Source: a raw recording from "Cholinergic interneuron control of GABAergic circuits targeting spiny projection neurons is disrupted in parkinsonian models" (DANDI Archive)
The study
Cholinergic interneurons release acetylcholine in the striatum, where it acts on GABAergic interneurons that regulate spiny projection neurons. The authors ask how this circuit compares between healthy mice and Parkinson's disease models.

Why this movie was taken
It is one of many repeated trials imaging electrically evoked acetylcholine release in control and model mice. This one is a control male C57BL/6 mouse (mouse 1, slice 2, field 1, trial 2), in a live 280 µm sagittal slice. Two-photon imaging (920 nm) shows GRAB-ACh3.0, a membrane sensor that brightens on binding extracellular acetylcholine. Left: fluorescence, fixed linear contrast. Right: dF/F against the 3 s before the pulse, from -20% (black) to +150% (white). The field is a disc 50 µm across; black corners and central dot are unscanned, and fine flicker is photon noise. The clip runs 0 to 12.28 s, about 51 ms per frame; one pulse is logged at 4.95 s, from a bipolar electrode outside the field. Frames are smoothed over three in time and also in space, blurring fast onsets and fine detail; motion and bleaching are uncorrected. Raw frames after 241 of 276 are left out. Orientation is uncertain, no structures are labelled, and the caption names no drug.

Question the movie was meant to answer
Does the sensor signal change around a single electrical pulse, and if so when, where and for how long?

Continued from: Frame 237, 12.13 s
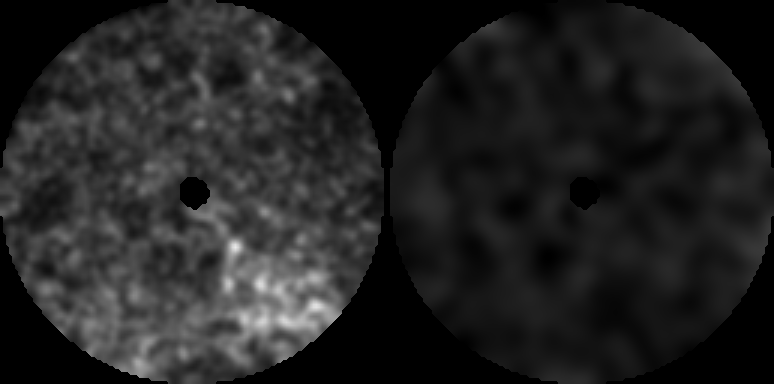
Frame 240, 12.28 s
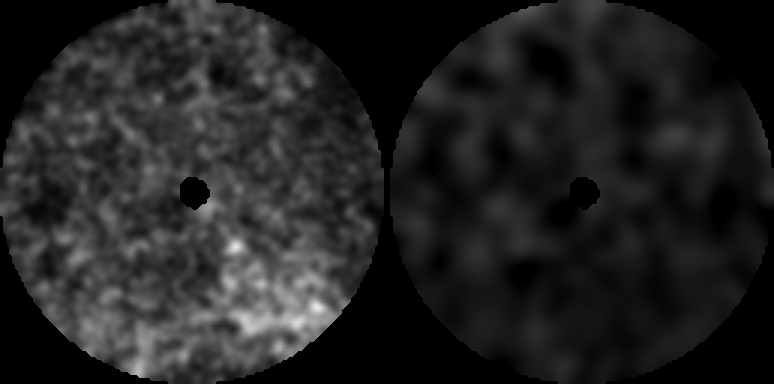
The striatal neuropil is still at rest as the clip ends, about 7.3 s after the pulse, and no acetylcholine release stands out over these last 150 ms. The GRAB-ACh3.0 map becomes more mottled at 12.28 s, but lifts and dips strengthen together across the field while the overall level stays near baseline. Release shared by many cholinergic axons would instead push the sensor mainly upward. The final frame has no following frame to average with, so stronger photon noise is the likely cause.

The clearest lift, a pair of faint patches between the centre and the rim away from the sensor-rich patch, is only hinted at by 12.23 s. The clip stops before it could show the decay expected of a real release, so a small spontaneous one cannot be excluded. The sensor-rich patch keeps its place. Nothing here changes the earlier reading of one brief evoked release followed by rest.

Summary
Striatal cholinergic interneurons send dense, overlapping axons through the neuropil. GRAB-ACh3.0 shows where their acetylcholine reaches sensor-bearing membrane, not which axon released it. For almost 5 s the tissue stayed at rest, with no release shared across the field, although sparse single-spike release and steady tonic acetylcholine could have gone unseen.

Around the pulse logged at 4.95 s, acetylcholine rose across most of the neuropil. The sensor reached roughly 45-65% above baseline beside the centre at 4.98 s, and the field average peaked at about 34% at 5.04 s. That average fell to 24% by 5.14 s, 15% by 5.24 s and 2-3% by 5.60 s, and was at its pre-pulse level by 5.96 s. Many axons probably released together, and acetylcholinesterase then cleared the transmitter; in other striatal slices, inhibiting this enzyme prolongs the same sensor's signal (PMC13449880). No second shared release appeared before the clip ended at 12.28 s. A slow dimming, about 8% to -1% before the pulse and on to -5% by the end, also occurs where the tissue barely responded, so it fits bleaching better than a firing pause.

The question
Yes: the sensor signal changes around the single pulse, and the movie answers this clearly for this trial. The faint lift at 4.88 s and clear rise at 4.93 s precede the logged pulse only because smoothing mixes in later frames. The response peaks at about 4.98-5.04 s, rises above noise over about 90% of the field without a travelling front, and fades over roughly 0.6-1 s with a time constant near 0.3 s. One sector bordering the sensor-rich patch rises only about 5%.

Exact onset, true peak and fine release sites are answered only partly, because of smoothing, scan timing and sensor kinetics. One control trial cannot show reliability, any disease difference, or whether axons were excited directly or through the network.

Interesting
1. The sector bordering the sensor-rich patch rose only about 5% while other neuropil brightened by a quarter to a half (4.98-5.24 s). It is not short of sensor fluorescence, and sideways movement was too small to hide a rise. It may hold fewer active varicosities, or sensor that acetylcholine cannot reach. I am fairly sure of the weak response, unsure of the cause. Bath-applied acetylcholine, then staining for cholinergic axons, would separate these.

2. The sensor-rich patch is split. A narrow band through it rose by about 48%, while bright membrane beside it rose by only about 9%, so baseline brightness is a poor guide to response. The band may be a dendrite or other process. I am fairly sure of the split, unsure of the identity. A cell fill or structural marker, with a saturating acetylcholine dose, would test this.

3. Most of the field decays along one exponential, but the band decays more slowly: about 25% at 5.34 s against 10% for the field, and 12% at 5.60 s against 2-3%. Locally lingering acetylcholine, or slower unbinding there, could explain it. I am moderately sure of the difference, from one trial. Repeat trials in this field, with and without an acetylcholinesterase inhibitor, would test this.

